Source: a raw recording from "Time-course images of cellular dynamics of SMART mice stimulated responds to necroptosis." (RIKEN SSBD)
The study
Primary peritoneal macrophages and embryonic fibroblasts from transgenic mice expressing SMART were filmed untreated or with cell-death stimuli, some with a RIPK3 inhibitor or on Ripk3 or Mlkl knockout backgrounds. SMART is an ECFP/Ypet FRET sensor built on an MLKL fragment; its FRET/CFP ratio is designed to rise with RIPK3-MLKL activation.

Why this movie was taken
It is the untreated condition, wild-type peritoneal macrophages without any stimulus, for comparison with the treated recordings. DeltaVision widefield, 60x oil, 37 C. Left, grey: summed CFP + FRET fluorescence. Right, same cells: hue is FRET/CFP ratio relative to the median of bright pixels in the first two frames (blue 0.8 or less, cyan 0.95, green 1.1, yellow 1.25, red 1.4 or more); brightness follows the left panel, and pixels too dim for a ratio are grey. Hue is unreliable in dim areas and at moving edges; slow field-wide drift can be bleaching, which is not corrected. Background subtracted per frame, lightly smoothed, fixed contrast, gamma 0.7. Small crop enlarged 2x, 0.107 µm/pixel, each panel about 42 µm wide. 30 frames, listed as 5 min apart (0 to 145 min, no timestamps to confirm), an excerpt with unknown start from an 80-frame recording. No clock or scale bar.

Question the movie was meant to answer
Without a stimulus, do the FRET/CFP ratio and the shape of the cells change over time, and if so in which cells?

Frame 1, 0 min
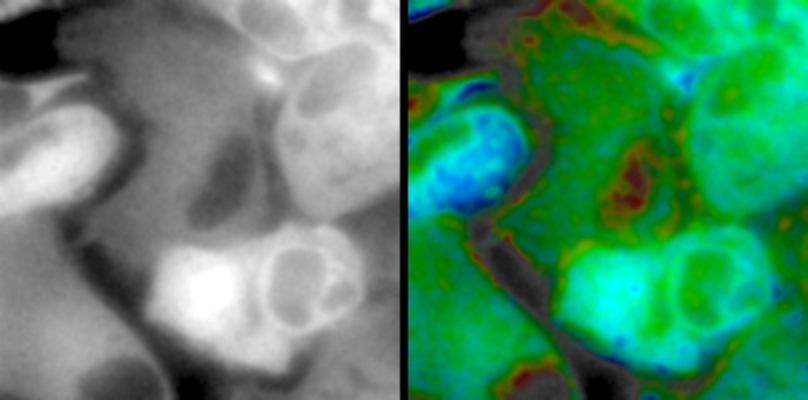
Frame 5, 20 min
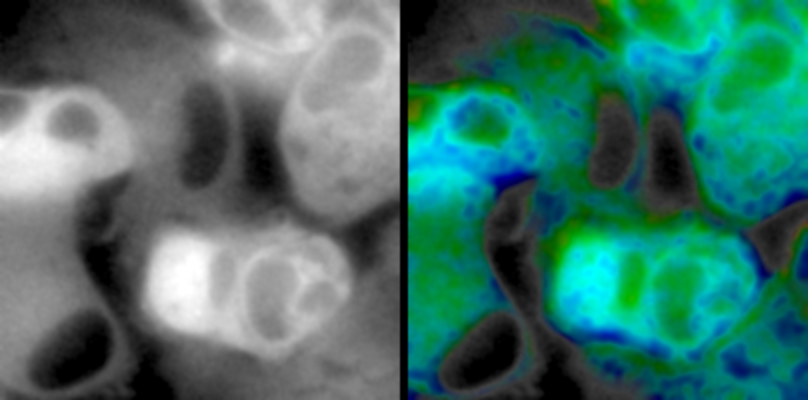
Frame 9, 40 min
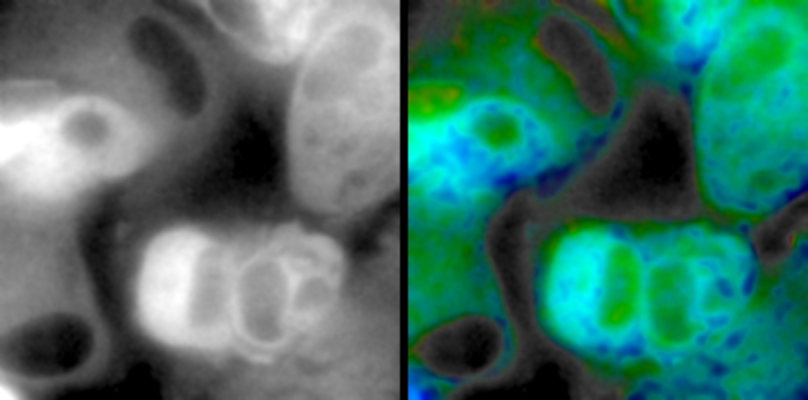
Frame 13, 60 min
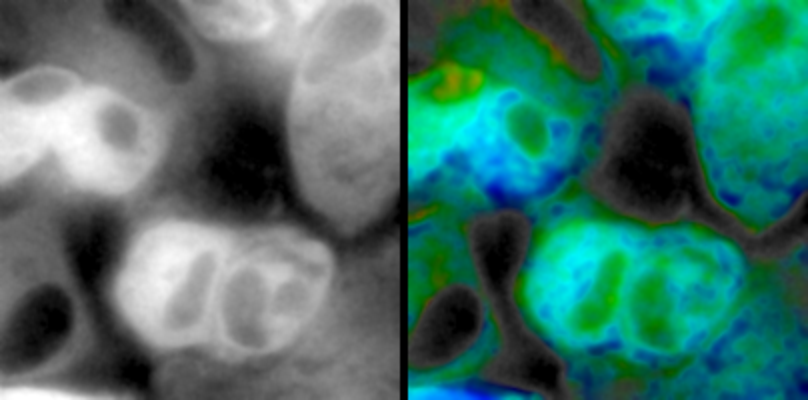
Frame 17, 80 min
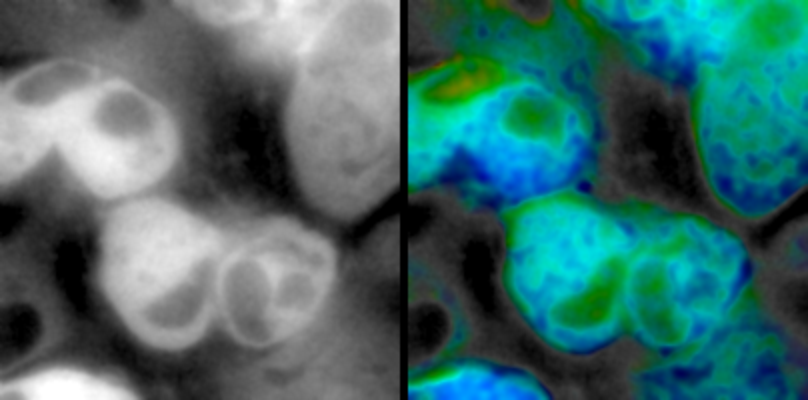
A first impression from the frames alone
A stable low-FRET state with a sharp border at cell contacts. The frames show the inner cell reading lower than its neighbours from the first frame. From about 85 min the lowest values occupy the cytoplasm away from its nucleus, and they stop sharply at the contacts with the outer cell and the lower left cell. The lower left cell looks similarly bright but reads higher, so brightness alone does not explain the difference. The very bright lower-edge cell is equally low. SMART is built to report a rise, so a persistent low state in a healthy cell is not explained by the background. I infer that candidates include partial sensor cleavage (for example by macrophage proteases), a different MLKL-fragment conformation, lower pH or higher chloride acting on Ypet, or short-wavelength autofluorescence. If it is a real state, resting macrophages may not share one baseline.

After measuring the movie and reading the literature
One resting macrophage reads slightly low throughout
In an unstimulated dish, one mouse macrophage gives a sensor reading about 5% lower than one similarly bright neighbour in all 30 frames, which looks like an ordinary cell-to-cell difference in sensor baseline whose cause the movie cannot reveal.

The decisive tests of cause (donor lifetime, acceptor bleaching, raw channels, a non-transgenic control) could not be run. What follows establishes a small difference in one cell, not its mechanism.

The movie asks whether unstimulated macrophages change their SMART ratio. The flagged point is a constant difference: the inner cell of the left-edge pair reads low. It does so against its lower-left neighbour in 30 of 30 frames, by 0.052 on average on a scale where the field is about 1, and against the outer cell in 24 of 24 frames where that could be measured. In the brighter matched bins it reads about 0.90 against 0.955. Jittering the regions keeps the order in 1182 of 1200 draws.

Artefacts were tested. The channels are misregistered by about half a pixel or more and the ratio falls slightly with brightness, which explains blue rims on other cells; correcting both leaves 0.054 in the late frames. Fixed shading is excluded, because the same pixels rise from 0.87-0.91 to 0.93-0.97 as one cell replaces the other. A sweep of constant background errors does not remove either mean gap.

Some measurements go against the reading. A background-insensitive slope supports the difference in only 16 of 20 frames for the lower-left cell and 13 of 20 for the outer cell. The border is submicrometre in only 2 of 7 fitted frames at the first contact, and 1.2 µm or less in 6 of 18 at the second, with almost no step in frame 17. The gap to the right-hand cell halves after correction. Widefield overlap may therefore contribute. Smoothing, background subtraction and the 8-bit hue display cannot create a difference that follows the cell, but they limit its accuracy; the excerpt hides whether it began earlier.

A step needs no special biology: a cytosolic sensor stays in its cell (established), so any per-cell offset ends at the membrane. Uneven acceptor maturation, broken sensor, cyan autofluorescence or lower pH would each suffice (inference). About 80% of harvested cells were CD11b+F4/80+, so cell identity is uncertain.

Replication is poor: 0 of 5 other movies shows a clean equivalent; one shows a brightness-independent difference and one a clipped low cell.

The nearest paper, the source (PMC9722793), reports no rise in untreated cells and plots change from time zero, which removes constant baselines. All that is left as new is one cell's offset of about 5%, a case of a known kind.

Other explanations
A) Optical, processing or overlap artefact as the main cause: about 25%. For: channel misregistration and intensity dependence; slope test weak for A-C (16/20) and near null for A-B (13/20); gradual A-B profile in most frames; cells overlap in widefield. Against: corrected A-C gap, matched bins, pixel swap and offset sweep.

The remaining 75% is a real difference in the cell's signal (70% ordinary, 5% a distinct sensor state). Its causes are not separable here; shares are judgement:
B) Acceptor maturation, partial cleavage or donor-only sensor: about 30%. For: stable, cell-wide. Against: no direct evidence; recombination is documented for viral delivery, whereas these mice were made by transposon.
C) Cyan autofluorescence or a different cell type: about 25%. For: about 80% of harvested cells were CD11b+F4/80+; a fragment-like object elsewhere is persistently low. Against: A's low signal is diffuse and A is as bright as C.
D) Lower pH or energetic stress: about 15%. For: CCCP precedent. Against: no loss of shape over the clip; YPet is listed among YFPs less sensitive to pH and chloride.
E) Distinct resting conformation of the MLKL fragment: about 5%. Nothing here separates it from B-D.

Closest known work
Nearest: PMC9722793 (opened, passages): same mice, cell type and condition; reports no rise without stimulus and plots change from time 0. Left as new: only that one untreated cell has a constant offset of about 5%.
PMC5038762 (opened, passages): review stating that unequal maturation changes the FRET ratio and that improved maturation reduced cell-to-cell variability. Same kind of spread; not SMART or macrophages.
PMC6203740 (opened, passages): original SMART sensor; ratio fell in CCCP-treated L929 cells. Induced and falling, not constant.
PMC4542544 (opened, passages): YFP/CFP recombination after viral delivery gives cells expressing only one fluorophore. Different delivery, larger effect.
PMC8418531 (opened, passages): ratio artefacts from background subtraction at thin edges. Relevant to rims and dim nuclei.
PMC10061362 (opened, passages): macrophage phenotypes differ in autofluorescence. Supports rival C in principle only.

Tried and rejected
Brightness alone: rejected for A-C by matched bins.
Stage-fixed shading: rejected by pixel swap.
Misregistration: real, corrected, leaves the A-C gap.
Constant background error: the offset sweep keeps both mean gaps, but the slope test is only 16/20 and 13/20, so a local overlap contribution is not excluded, especially for A-B.
ROI placement: jitter keeps A<C in 1182/1200.
Sharp border at both contacts: not upheld; A-C sharp in 2 of 7 fitted frames, A-B in 6 of 18.
L as a second low cell: weak support only (cut, clipped).
Repeated frames: none.

